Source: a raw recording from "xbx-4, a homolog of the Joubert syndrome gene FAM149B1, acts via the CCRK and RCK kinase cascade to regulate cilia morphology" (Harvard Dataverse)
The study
The authors study xbx-4, the worm homolog of the Joubert syndrome gene FAM149B1, in sensory cilia. They filmed GFP-tagged XBX-4 in amphid, phasmid and AWA cilia of live wild-type and dyf-18 mutant worms. DYF-18 is the worm CCRK kinase.

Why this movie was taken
It is one of many recordings made to look for XBX-4 particle movement by kymograph and measure velocities. All recordings were deposited, including those filed as not moving or discarded, so movement should not be assumed. This is a dyf-18(ok200) head, imaged at the cilia of the AWA olfactory neuron. Grey is XBX-4::GFP (488 nm), from a gpa-4-derived AWA promoter (promoter and tag order inferred from the file name). Dendrites and autofluorescence may also show. Single plane, one panel, 512 x 512 px, 0.133 µm per pixel; 425 frames, 0.301 s apart, 0 to 127.5 s. No stimulus is recorded; age, immobilisation and orientation are unknown. Lightly smoothed, fixed contrast, gamma 0.5 (brightest spots may clip), no bleach correction. Probably motion-aligned by the authors: shifting black edges and whole-image jumps or rotations can be artefacts. Out-of-plane events are missed.

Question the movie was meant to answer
In a dyf-18 mutant, where is XBX-4::GFP in the AWA cilia, and does any of it move along them or stay in place?

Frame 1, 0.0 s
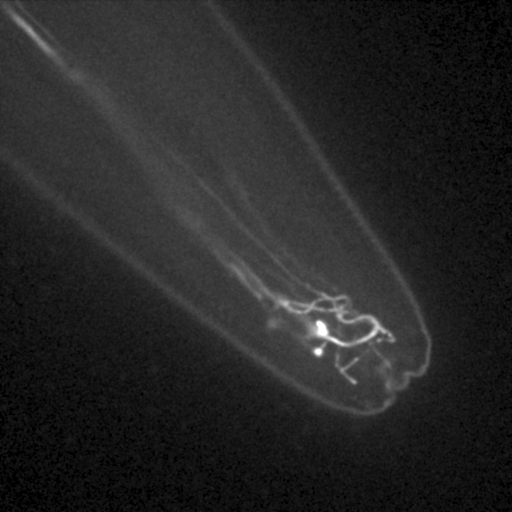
AWA is a paired olfactory neuron that sends a dendrite to the nose, where it ends in a cilium that, in wild type, branches repeatedly inside the amphid sheath glia (PMC3965213) and carries odorant receptors such as the diacetyl receptor ODR-10. Cilia are built and maintained by intraflagellar transport (IFT): motors carry trains of cargo along axonemal microtubules from the base and back. In other work, DYF-18/CCRK activates the MAK-family kinase DYF-5, which restrains cilium length and promotes AWA branching (PMC9391949). This mutant therefore tests whether XBX-4 still enters AWA cilia without DYF-18, and whether it travels or stays put.

At the start, XBX-4::GFP is inside the ciliary arbor, tracing it well behind the nose tip. It is most concentrated in a compact body, probably a ciliary base or swollen dendritic ending, from which a thick, curved process runs forward and then bends back. Finer branches, some sharply kinked, carry less, and a short stalk ends in a bright bulb, perhaps a local accumulation. Looping filaments behind the front bend may continue the same cilium or belong to the other AWA. Fainter lines farther back could be dendrites or ciliary processes that run backward, while the body outline is probably autofluorescence. Signal along most processes is fairly continuous; one frame cannot show whether any of it moves.

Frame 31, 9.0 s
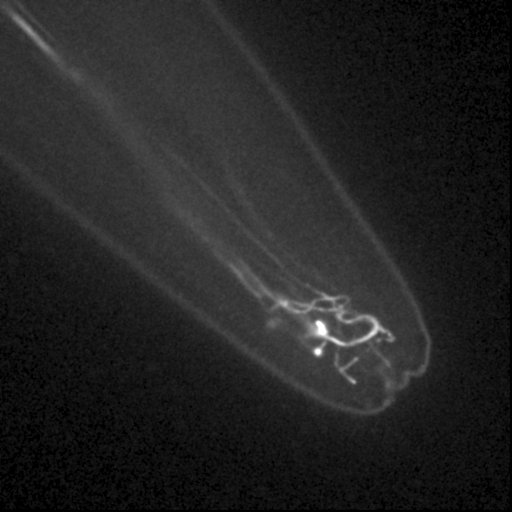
XBX-4 is streaming through the AWA cilium although the cilium's outline stays still. Faint bright packets leave the compact body, run forward along the thick process, round its front bend, and continue backward along the looping filaments. The thick process and the upper loop are therefore one recurved cilium, and the compact body is probably its base, because the outward stream starts there.

The packets gain speed with distance: about 0.55 µm/s over the first 4 µm, 0.75 µm/s over the next few, and about 1.5 to 1.7 µm/s after the front bend and in the loop. In other amphid cilia, kinesin-II alone moves at roughly 0.5 µm/s, OSM-3 alone at about 1.2 µm/s, and the two together at about 0.75 µm/s (PMC3112216). XBX-4 here is therefore probably carried by IFT trains whose drive passes from slow to fast motors. A steep tilt of the proximal process could also lower the apparent speed there.

The compact body, the stalked bulb and the kinked branch keep their places. These are persistent accumulations beside a moving population, and no travelling packet is resolved in the kinked branch or the bulb's stalk.

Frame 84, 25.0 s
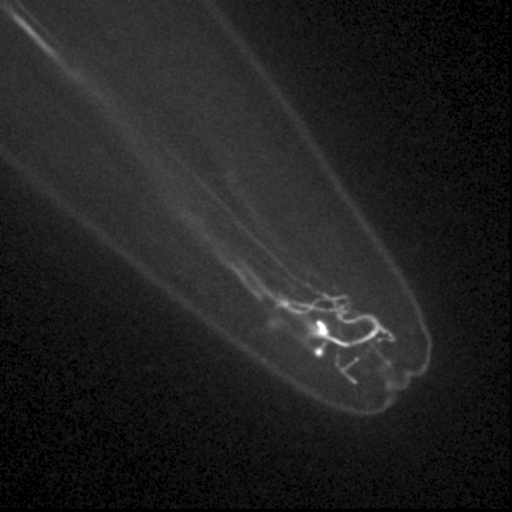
AWA keeps sending XBX-4 outward through the recurved cilium. An especially bright packet passes the front bend at 11 to 14 s, and an equally bright one runs back along the upper loop from about 16 to 21 s at 1.6 µm/s, consistent with the same packet. Another leaves the compact body near 13 s and has covered about 7 µm by 25 s. Many weaker packets accompany them, several seconds apart.

The gradient of speed repeats: about 0.5 µm/s near the base, 0.7 µm/s along the middle of the thick process and more than 1 µm/s beyond the front bend. Diffusion would not give packets that keep one direction and the same local speed, so motor-driven transport is the best reading. The constancy of the thick process is thus a steady flow: material leaving forward is replaced from the base.

The looping filaments look slightly changed from moment to moment mainly because packets of different brightness pass along them, although a little bending or focus change may add to it. The stalked bulb dims gradually along with the tissue autofluorescence, so bleaching, helped by defocus, explains this better than loss of XBX-4.

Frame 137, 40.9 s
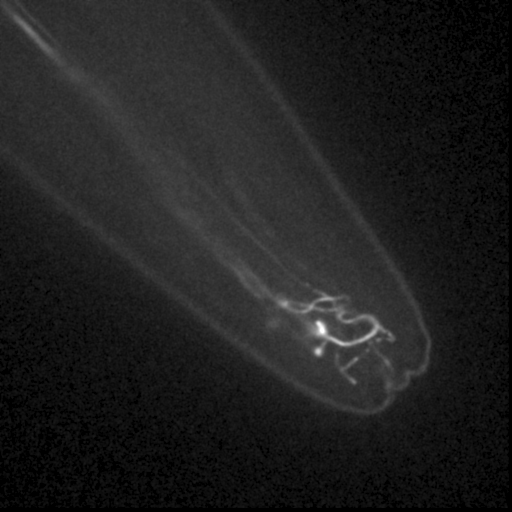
AWA shows two-way XBX-4 traffic in the outer part of this cilium. The outward stream continues: the bright packet that left the base near 13 s rounds the front bend by about 33 s and a packet consistent with it runs the length of the upper loop from about 34.5 to 40.5 s, a trip of some 27 µm in about as many seconds. Between 25 and 27.5 s a packet travels the other way along the loop, toward the base, at roughly 1.7 µm/s. Just after it meets the outward traffic, a slower packet sets off outward at about 0.5 µm/s. Returning packets are much rarer than outgoing ones, perhaps because dynein-driven return trains carry less XBX-4 or are too faint to resolve.

The stream does not stop where the loop ends. Weaker packets continue backward along one of the paired strands at about 1.3 µm/s, so this strand is probably the distal part of the same cilium, running back alongside the dendrites.

The forward arm of the kinked branch now continues as a faint, beaded line. Its beads do not advance, and a slight tilt or focus shift that reveals an existing stretch fits better than growth.

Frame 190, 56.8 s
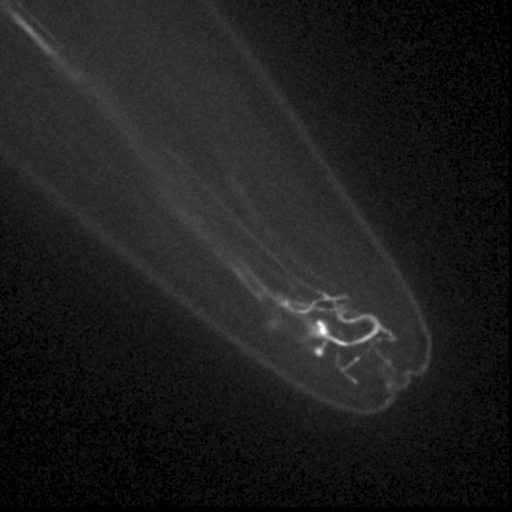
AWA's XBX-4 stream runs on unchanged, at 0.6 µm/s near the compact body, about 0.75 µm/s farther along the thick process, and 1.4 to 1.6 µm/s through the front bend and upper loop. Several strong packets cross the loop toward the rear between 50 and 57 s. Nearly a minute without net redistribution is therefore not stillness: delivery is matched by removal or by continued passage into the rear strand, where weak packets still move backward at about 1.2 µm/s.

The kinked branch behaves differently. The spot midway along its forward arm holds its place while packets in the thick process would have covered its whole length within seconds, so it is more likely a fixed cluster or a varicosity than a train. Either this branch lacks traffic or its traffic is too faint to resolve.

Near 49 s the compact body, bulb and loop base brighten slightly together within about a second. A small focus step explains a change shared by such distant structures better than a pulse of transport.

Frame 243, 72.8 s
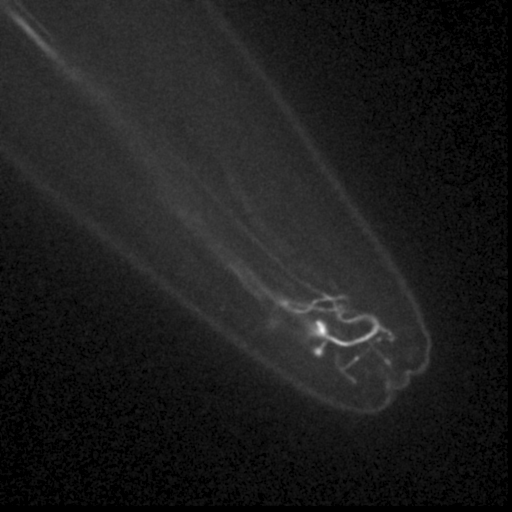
AWA continues to send XBX-4 outward, with the same acceleration from about 0.6 µm/s near the base to 1.6 µm/s in the upper loop. Between about 69 and 72 s one packet runs the opposite way along the loop, from its rear end toward the base, at roughly 2.3 µm/s. This is faster than the 1.1 to 1.35 µm/s reported for dynein-driven return in other amphid cilia (PMC3112216), but it is a single track and its speed is only approximate. Its direction supports the view that some XBX-4 is recycled and does not simply accumulate distally.

The spot midway along the kinked arm keeps its place, far longer than a train would need to cross it, which strengthens the case for a fixed cluster or varicosity. The thin neighbouring branch has a similar resident spot at its visible forward end, and no packet is seen travelling out to it. If this is a true ciliary tip, XBX-4 may collect there, but the branch could simply leave the focal plane.

The bulb and the loops fade slowly, as does the surrounding tissue, which points to bleaching and focus drift more than to remodelling.

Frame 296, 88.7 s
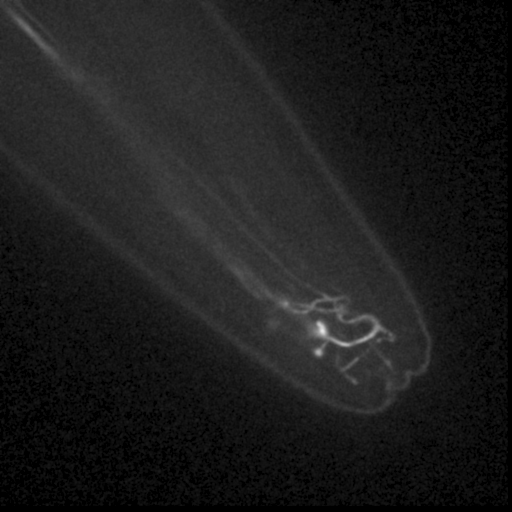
AWA's outward XBX-4 traffic persists almost 90 seconds into the recording. A strong packet, or a short run of them, leaves the compact body at about 83 s and moves along the thick process at 0.5 µm/s, while earlier packets cross the front bend at about 1.3 µm/s and the loop at 1.6 µm/s. The speeds match those of the first minute, so illumination has not visibly slowed the transport. Packets can no longer be resolved in the rear strand, which is now faint and out of focus; this does not show that movement there has stopped.

The bulb stays on its stalk but remains dim and slightly soft. Its slow fading fits bleaching with defocus and gives no sign of XBX-4 being carried away along the stalk.

The spot midway along the kinked branch looks weaker at this moment, but it is still detectable in place, so a fluctuation in focus or noise is more likely than dispersal. The thin neighbouring branch continues faintly past its forward spot, so that spot is probably not a ciliary tip.

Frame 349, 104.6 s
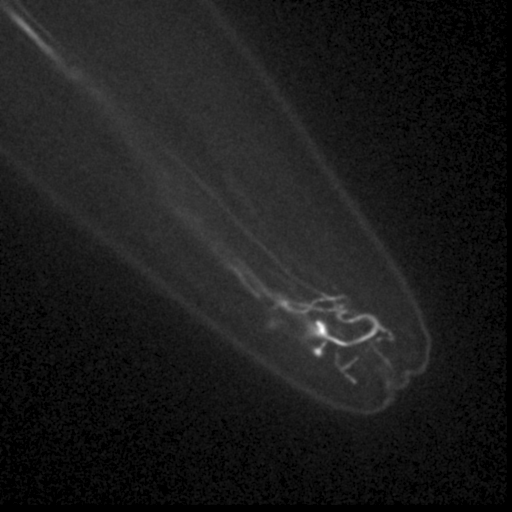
AWA sends a bright XBX-4 packet back toward the base. From about 99.5 to 103.5 s it runs some 9 µm along the upper loop, from the loop's rear end to the front bend, at roughly 2.3 µm/s, against the outgoing stream. This is the clearest return run so far. A matching signal can be traced in the rear strand from about 97 s, so the packet probably came from farther out than the loop. It is the behaviour expected of retrograde IFT, although no motor is labelled. Outgoing packets continue around it, and the group that left the base near 83 s reaches about 6 µm by 95 s.

Between about 95.5 and 96.5 s the fine arbor changes in one step: the beaded forward stretch and the midway spot of the kinked branch drop out, the bulb and compact body sharpen, and the paired rear strands stand out again. Retraction, or transport emptying the arm, is unlikely because distant structures switch together within about a second. A small head tilt or focus step explains them all. The neighbouring branch's spot also weakens without any packet leaving it.

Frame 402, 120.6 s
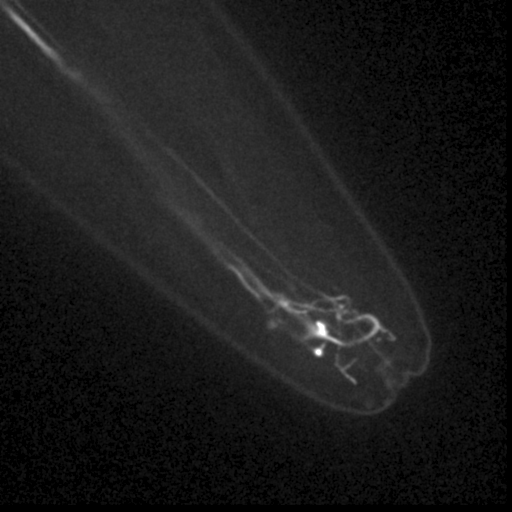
AWA's XBX-4 traffic continues through this interval: strong packets cross the upper loop toward its rear end between 104 and 109 s and again after 111 s, at about 1.5 µm/s, fed by slower packets of about 0.6 µm/s leaving the compact body.

At about 118 to 119 s the bulb, the compact body, the paired rear strands and the upper part of the thick process brighten together while the lower, near part of the thick process and the kinked arm dim. This could suggest XBX-4 draining back toward the base, but the change takes about one second everywhere at once, whereas even fast packets need many seconds to cross the cilium. A focus step or head tilt accounts for it better, and outgoing packets are moving again immediately afterwards. The bulb's brightness this late also argues that much of its earlier dimming was defocus and not loss of XBX-4.

The new plane shows a tapered signal running backward from the compact body, which may be the dendrite entering the ciliary base. The looping filaments look rearranged, but remodelling cannot be inferred across this step. Without DYF-18, AWA still supports sustained, mainly outward transport of XBX-4.

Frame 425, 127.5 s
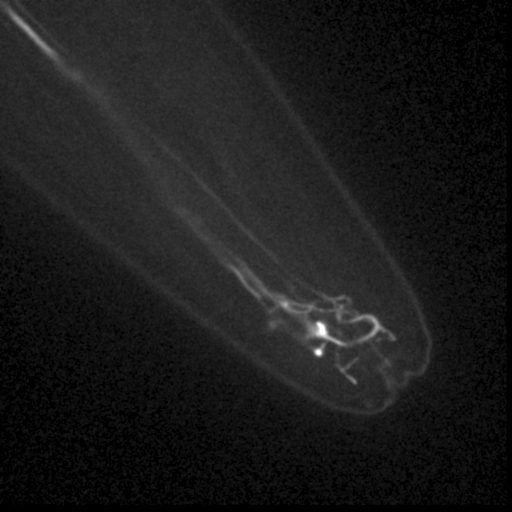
AWA ends the recording still sending XBX-4 outward. In these last seven seconds packets leave the compact body at about 0.5 µm/s, pass along the thick process at 0.7 µm/s and run through the front bend and upper loop at about 1.2 to 1.3 µm/s. With the rear strand back in focus, weak packets appear to move along it too, at a similar speed, though so short a stretch makes this less certain. The compact body, stalked bulb and curved process keep their positions because the traffic passes through them without visible net change.

Only faint parts of the arbor differ in outline. Passing packets account for some of the changes in the loop, and slight focus drift for the softer kinked branch and front spot.

Overall, XBX-4 enters and moves along AWA cilia without DYF-18. Most resolved traffic runs outward, accelerating with distance from the base, and occasional packets return. DYF-18 is therefore not required for XBX-4 to be transported, but without a matched wild-type measurement its speed, frequency or balance could still be altered. The bulb and the kinked branch hold XBX-4 without resolvable traffic, so a moving and a resident population coexist.

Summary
AWA's cilium branches inside the amphid sheath and carries odorant receptors. Motors supply it by intraflagellar transport (IFT), and in other work DYF-18 acts through DYF-5 to limit cilium length and shape AWA branches (PMC9391949). In this dyf-18 mutant, XBX-4::GFP fills a compact body (probably the ciliary base), a thick curved process, looping filaments, finer kinked branches and a stalked bulb. These structures keep their places from 0 to 127.5 s.

Within this fixed outline XBX-4 moves throughout. Packets leave the compact body, follow the thick process forward, round its front bend and run backward along the upper loop. In most of the recording weaker packets can be followed on into one of the paired rear strands. Speed rises from about 0.55 µm/s near the base, through 0.7 µm/s, to about 1.3 to 1.6 µm/s in the loop. A few packets return toward the base, most clearly at about 25 to 27, 69 to 72 and 99.5 to 103.5 s. Distant structures change together near 49, 96 and 118 s, which favours tilt or focus steps over transport or growth, and the whole head dims gradually by bleaching.

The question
The movie answers both parts. XBX-4 occupies the AWA cilia without DYF-18, and part of it moves along them while part stays in place. At least 12 to 18 outgoing packets per minute are resolved at one point, and weaker ones are probably missed. Two other recordings of this mutant (016 and 008) also show mainly one-way movement, at roughly 0.8 to 1.3 and 0.4 to 0.8 µm/s.

The compact body and bulb persist, as does a spot on the kinked arm until the focus step near 96 s. No traffic is resolved in the bulb's stalk, the kinked branch or its thin neighbour, where the signal may be too weak. DYF-18 is not required for XBX-4 transport, but I cannot say whether its loss alters it: the two wild-type recordings examined (053 and 060) gave no clear tracks along the lines I drew, and their dense arbors and focus changes make that a poor comparison.

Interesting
First, XBX-4 accelerates along the cilium. In other amphid cilia kinesin-II alone moves at about 0.5 µm/s, both kinesins together at 0.75 µm/s and OSM-3 alone at about 1.2 µm/s (PMC3112216), so a handover from slow to fast motor is a good guess. Tilt of the proximal process could mimic part of it. I am confident of the acceleration as projected, less so of its cause. Two-colour imaging with kinesin-II, OSM-3 and an IFT marker, with wild-type controls and z-stacks, would test it.

Second, this cilium doubles back: the outward stream turns at the front and runs backward past its own base. It could be overgrown, as dyf-18 loss elongates cilia in other work, with too little room at the nose. The path is clear from the moving packets, but the link to dyf-18 is a guess. A membrane marker and three-dimensional wild-type comparison would help.

Third, a short stalk carries a bright bulb throughout. It could be a stunted branch whose tip collects XBX-4, or a membrane swelling. In another recording of this mutant (016), packets run toward a bright terminal bulb, which makes a tip accumulation plausible. I am confident that it persists, but unsure what it is; photobleaching would test whether its protein exchanges.

